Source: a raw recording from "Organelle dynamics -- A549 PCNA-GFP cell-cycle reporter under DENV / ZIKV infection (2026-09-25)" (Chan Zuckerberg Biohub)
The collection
Live A549 human lung adenocarcinoma cells, endogenously tagged with PCNA-GFP, were filmed uninfected (well C2) or with Dengue (C3) or Zika virus (C4), both at MOI 5, 33 fields per condition, to follow a cell-cycle marker during infection. Seeding was 70,000 cells per well.

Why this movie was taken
It is one field of the Zika well, not chosen for what it shows; it may be uneventful. Left: PCNA-GFP fluorescence (white), a reporter of S-phase DNA replication foci. Right: label-free phase of the same field, one plane. 91 frames, 30 min apart, from 3 h to 48 h after infection; 0.227 µm per pixel. No channel reports which cells are infected. The fluorescence is a projection that may not span the cells' whole depth, reduced in size and shown at gamma 0.55 with fixed contrast; the brightest parts can saturate, and grey level is not linear with intensity. Bleaching, drift and focus are uncorrected. Fields of one well can overlap, so they are not independent replicates.

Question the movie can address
Over 3 to 48 h after Zika virus was added, do the PCNA-GFP signal and the cells' number, shape and behaviour change, and if so when and in which cells?

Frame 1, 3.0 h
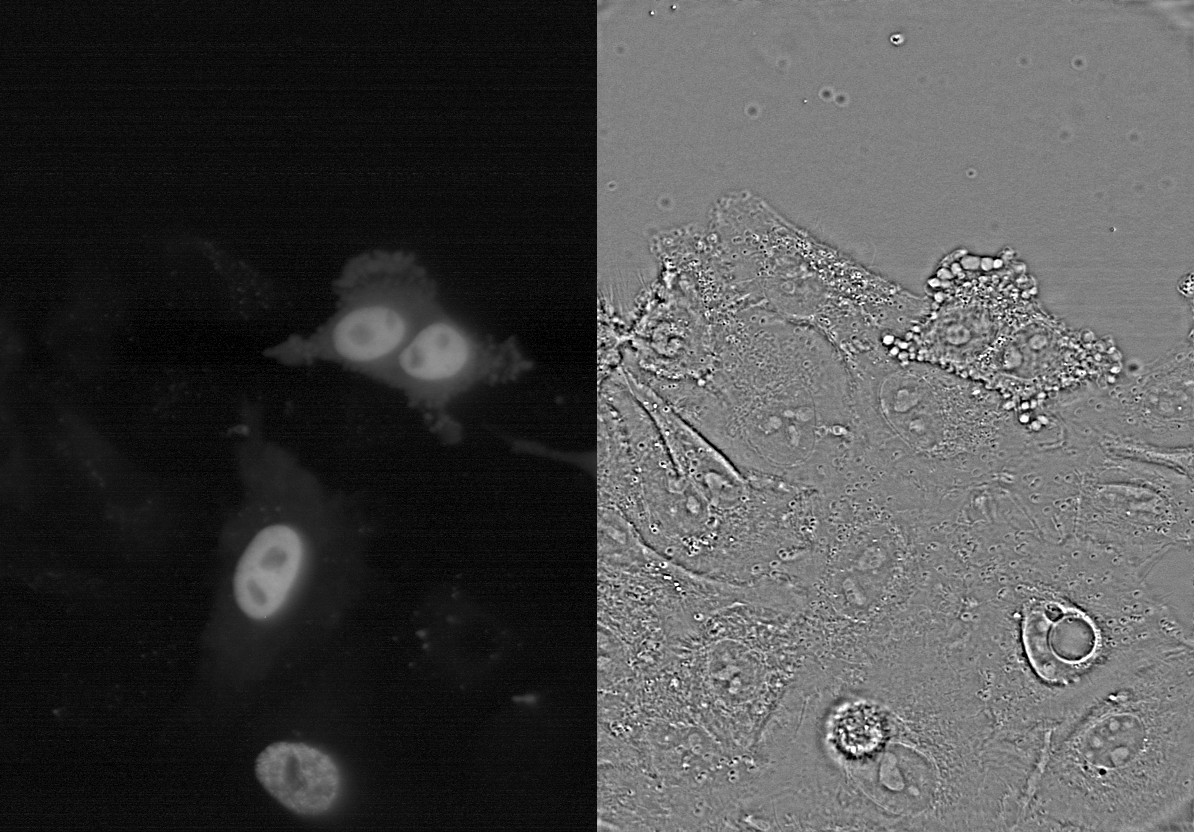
These A549 lung carcinoma cells report their cell-cycle state through PCNA, the sliding clamp that encircles DNA and tethers polymerases at replication forks. In G1 and G2, PCNA is spread through the nucleoplasm and left out of nucleoli; in S phase it gathers into foci whose pattern changes as replication proceeds. Zika virus copies its RNA on remodelled ER membranes in the cytoplasm, so any effect on PCNA would probably be indirect, through cell-cycle arrest, stress or death. At 3 h, entry and early translation are the expected stages, and no signal here identifies infected cells.

The cells form a flat, spread sheet bordering open substrate. Only four nuclei carry strong PCNA-GFP although phase shows many more, so the tag is probably expressed in only some cells, and dim nuclei cannot be staged. Three bright nuclei have smooth PCNA with dark nucleoli, consistent with G1 or G2; the lowest is granular, suggesting replication foci and S phase. Two of the smooth nuclei lie side by side in a body fringed with blebs, either a binucleate cell or two closely apposed cells, perhaps sisters. Its blebbing, a rounded granular cell or remnant and a cell with a large vacuole are already present, so they form the baseline and cannot readily be credited to viral replication.

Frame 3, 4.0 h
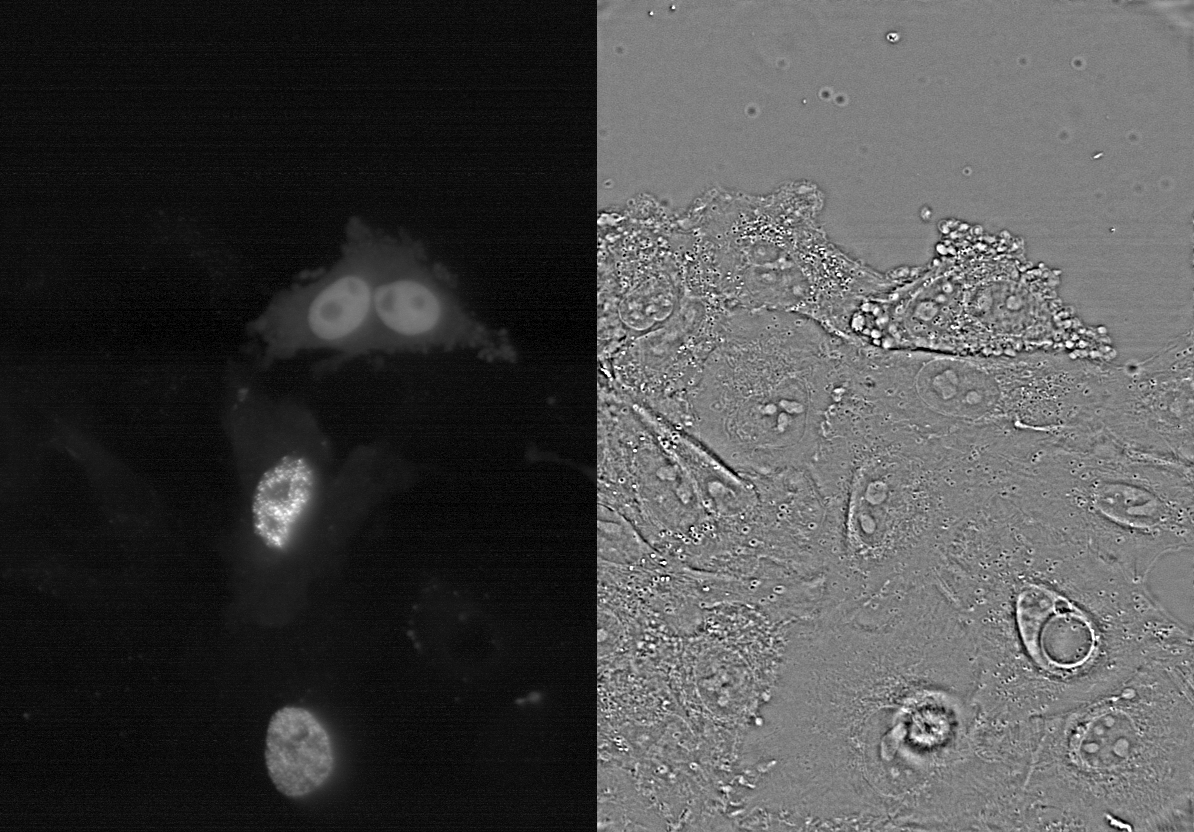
The middle labelled cell has probably just entered S phase. Its PCNA was still smooth around dark nucleoli at 3.5 h, but by 4 h it has condensed into many bright foci across the nucleus, with dimmer nucleoplasm between them. That is what loading a diffuse pool of clamps onto DNA would produce as replication origins fire, and it argues that this cell was in G1 rather than G2. Such abrupt, strong foci could also mark replication stress or DNA damage; whether they persist and mature through S-phase patterns over the next hours will help decide. Phase shows an intact nucleus with two nucleoli and a spread cell, so it is not visibly dying, and one switch this early cannot be tied to Zika.

The lowest nucleus stays granular, consistent with continuing S phase, while the paired nuclei stay smooth. That pair moves as one unit within a shared outline, still blebbing but with a straighter edge against the sheet, which fits either a binucleate cell or tightly joined sisters.

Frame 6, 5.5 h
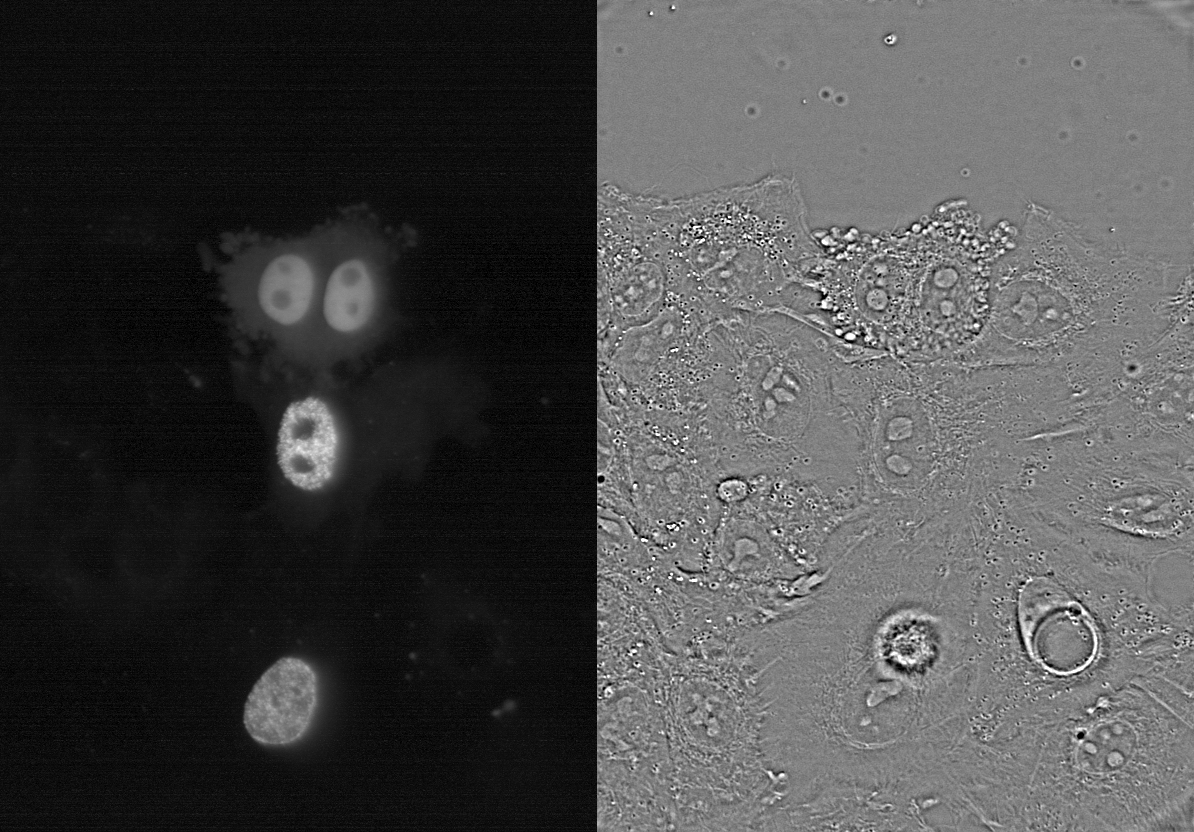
The middle cell is now settling into S phase. Between 4 and 5.5 h its coarse, separate PCNA foci give way to a finer, denser speckle that fills the nucleoplasm and sharply spares two nucleoli. That is the known early-S pattern, when clamps sit at many small replication sites across euchromatin. Its persistence for 1.5 h in an intact, moving nucleus favours replication over damage, without excluding replication stress.

The lowest nucleus stays granular, so it is probably still replicating; a brighter rim might herald mid-S peripheral foci, but is too slight to stage. The rounded granular body lies over or within this spread cell and shifts off its nucleus, carrying no evident PCNA-GFP, so it is probably a remnant or engulfed material.

The blebbing pair contracts into a rounder body while its smooth nuclei rotate and separate inside continuous cytoplasm, strengthening the binucleate reading. Blebs and cortical contractility persist without death; nothing yet points specifically to Zika.

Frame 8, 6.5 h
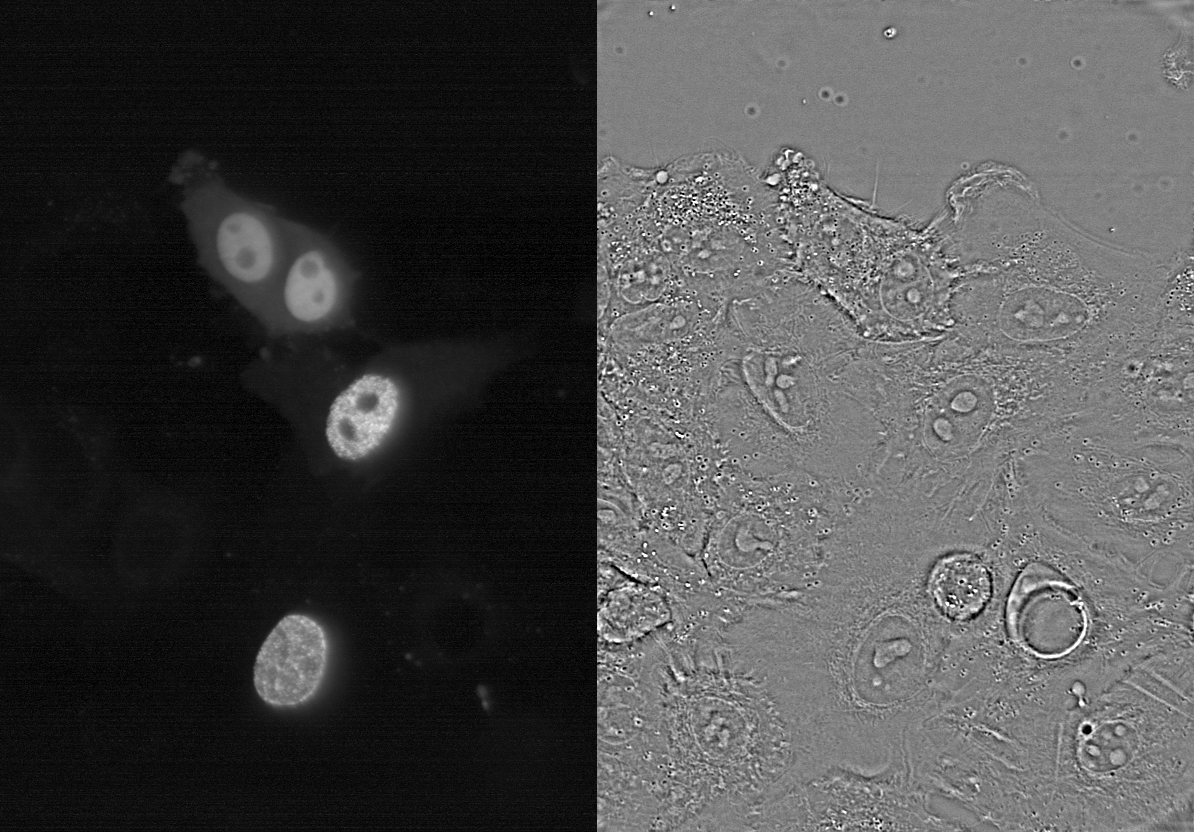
The blebbing binucleate body is switching from contraction all round its margin to polarised spreading. Between 6 and 6.5 h it elongates along the sheet border, and its blebs, which had fringed most of the cell, collect mainly at the end nearest open substrate. Probably cortical contractility has become concentrated there while adhesion stabilises the rest. Both nuclei keep smooth PCNA, so recovery of shape comes without S-phase entry and argues against the blebbing being early death. Its neighbour pushes a ruffled lamellipodium into the space, a sign of active actin-driven migration.

The middle cell keeps dense fine foci as its nucleus turns and travels, consistent with ongoing early S phase, now 2.5 h after onset. The lowest nucleus stays mottled, with no clear stage change.

The granular body has moved clear of that nucleus toward the vacuolated cell, making engulfment less likely and a loosely attached rounded cell or remnant likelier. A round cell appears at the field's side at 6 h and becomes irregular by 6.5 h; mitosis or detachment could explain it. Nothing points specifically to Zika.

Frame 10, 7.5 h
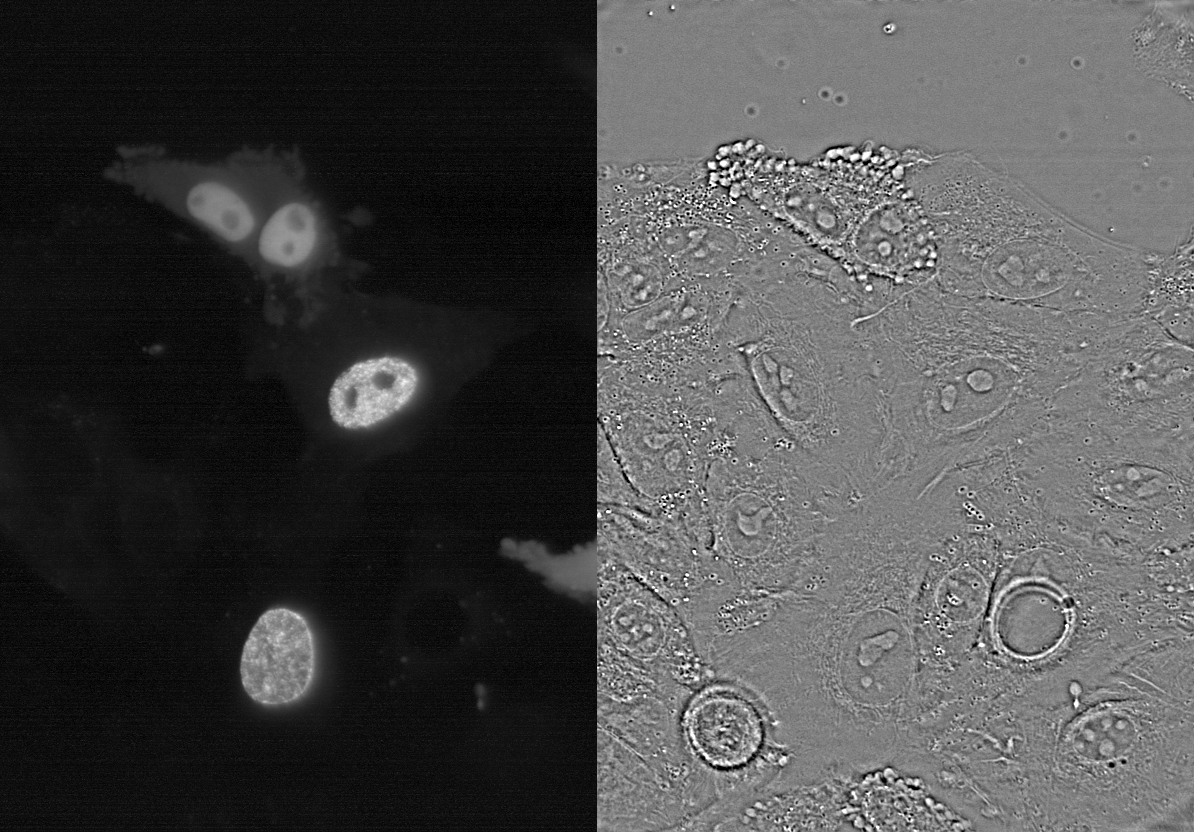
The sheet is still dividing: a spread cell in its lower part, whose nucleus looked coarsely granular at 6.5 h, balls up in place by 7.5 h, most likely mitotic rounding. Another cell at the field's margin is round with taut retraction fibres at 7 h and lower and blebbing by 7.5 h, as expected if it is respreading after mitosis, though its daughters are not resolved. Neither carries visible PCNA-GFP, so phase supports this reading alone.

The granular body beside the vacuolated cell was a living rounded cell, not a remnant: it flattens by 7 h and shows a nucleus with nucleoli by 7.5 h.

The binucleate cell's polarised spreading was short-lived. It smooths at 7 h, then blebs erupt at both ends and along its free edge, suggesting fluctuating cortical contractility; both nuclei keep smooth PCNA. Its neighbour's ruffle withdraws.

The middle cell retains fine replication foci, 3.5 h after onset. A PCNA-GFP-filled protrusion enters from outside the field, its nucleus unseen. Nothing suggests Zika-induced arrest or death.

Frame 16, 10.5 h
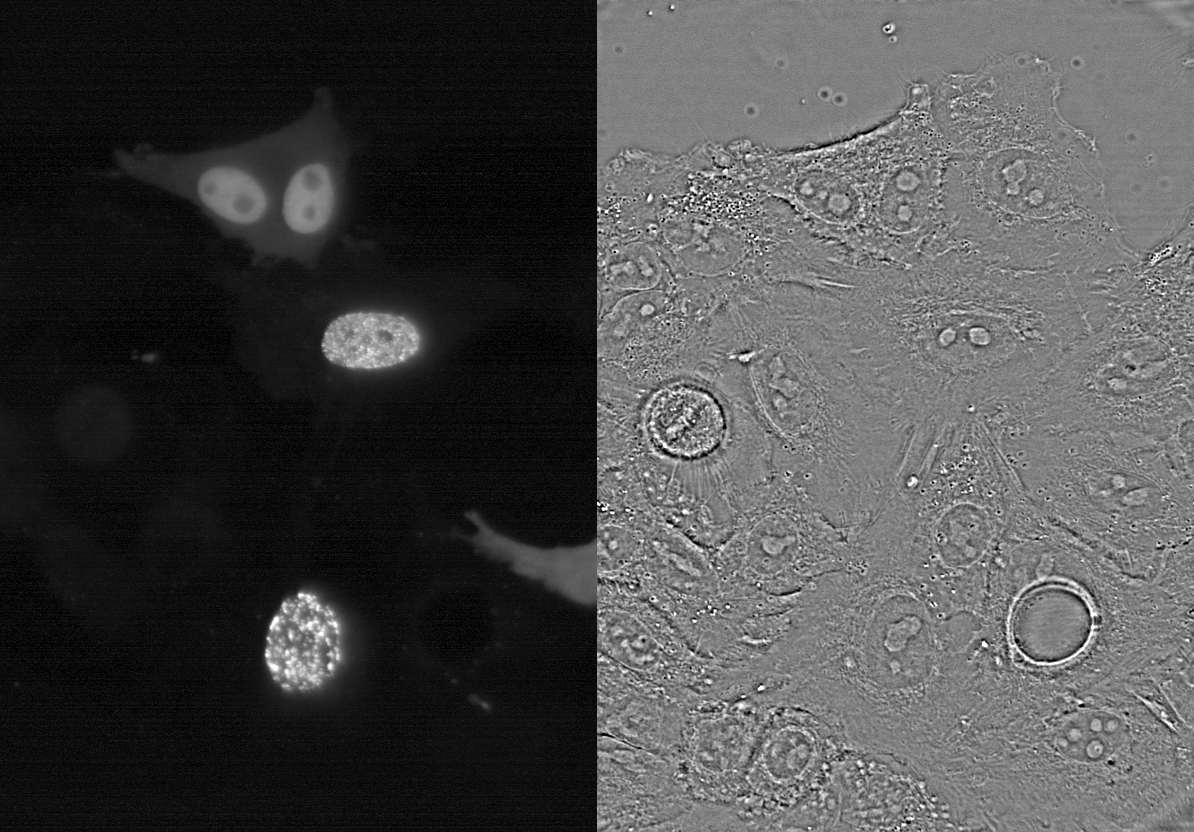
The lowest cell is moving from its long granular stage towards late S phase. Its PCNA stays finely mottled to about 9 h, then gathers into larger foci from 9.5 h. By 10.5 h these are bright and separate, many at the nuclear rim, over a dimmer nucleoplasm. Clamps probably now concentrate on clustered, later-replicating heterochromatin. The order and timing, at least 7 h after S phase began, favour progression over replication stress, without excluding it. The middle cell keeps dense, slightly coarser foci 6.5 h after onset.

Phase confirms mitosis: the rounded lower cell splits by 8 h and its daughters flatten, with nuclei re-formed by 10.5 h. Another cell rounds between 10 and 10.5 h, with a chromosome band suggesting metaphase and faint, diffuse PCNA-GFP, as expected once the nuclear envelope has broken down.

The binucleate cell loses most blebs by 10.5 h and stretches along the border, its nuclei still smooth. So far, replication and division continue without visible arrest in these cells, whose infection status is unknown.

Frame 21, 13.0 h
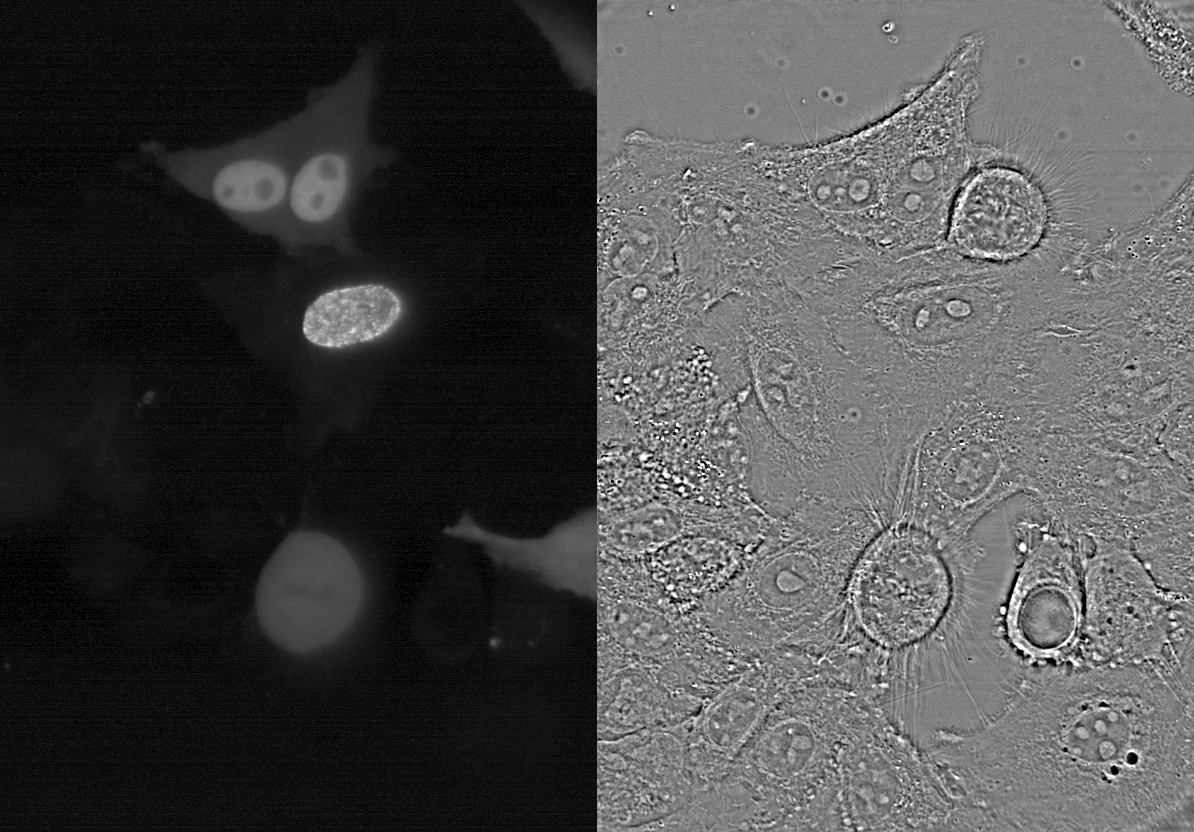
The lowest cell finishes S phase and enters mitosis. Its late-replication foci thin to a few, mostly peripheral, by 11 h as PCNA refills the nucleoplasm around a dark nucleolus, consistent with clamps being unloaded from completed DNA. PCNA is almost smooth by 11.5 h, indicating G2. The nucleolus fades at 12.5 h, probably in prophase. By 13 h the cell is round, anchored by retraction fibres, and PCNA fills it except for a dark bar, probably the metaphase plate. G2 lasted only about 1–2 h, so no checkpoint delay is evident.

The middle cell keeps replicating; its brighter nuclear rim suggests a move towards mid-S, 9 h after onset.

Mitosis continues elsewhere: the earlier metaphase cell splits by 11 h, another rounds and appears to divide by 12 h, and the binucleate cell's neighbour rounds at 13 h. The vacuolated cell contracts at 12.5 h and blebs beside a second body; division or retraction could explain this. The binucleate cell's nuclei stay smooth.

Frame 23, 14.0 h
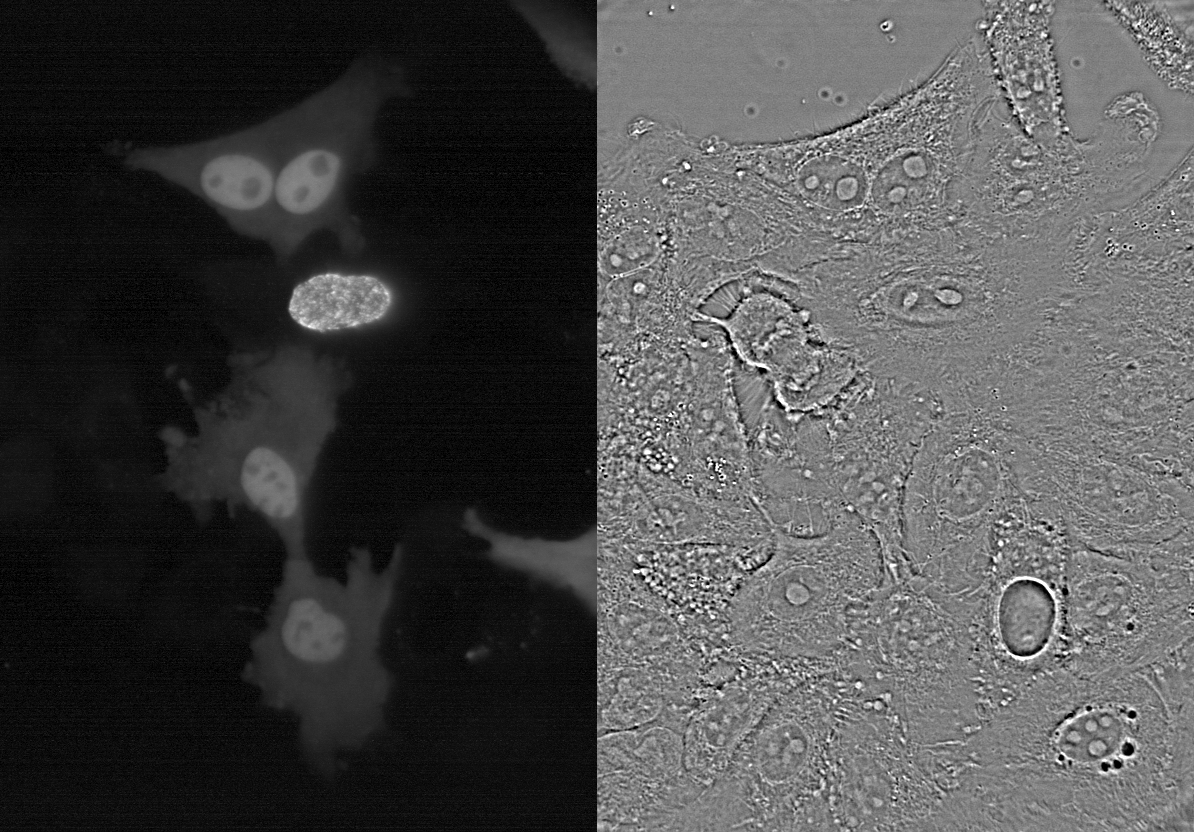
The lowest cell completes mitosis with no visible delay. Within 30 min of its probable metaphase it has two daughters, already spreading with blebbing edges, and PCNA is concentrating in lobed nuclei as their envelopes re-form and import resumes. By 14 h the nuclei are rounder and brighter with several dark nucleoli, and a narrow bridge, probably awaiting abscission, still joins the daughters. Their smooth PCNA fits early G1, and their spreading helps refill the gap in the sheet.

The vacuolated cell has probably divided too. One cell rounded on retraction fibres at 12.5 h; by 14 h two spread cells lie side by side in its place, the newer with its own nucleus and nucleoli, and only the other holds the vacuole. The binucleate cell's neighbour also appears to divide by 13.5 h: one daughter flattens while the other elongates into open substrate. Another spread cell contracts abruptly by 14 h into a bilobed body on taut retraction fibres; mitosis or simple retraction could explain it.

The middle cell still replicates 10 h after onset, its foci slightly coarser at the rim. Small dark droplets increase around one lower nucleus, a change not specific to Zika.

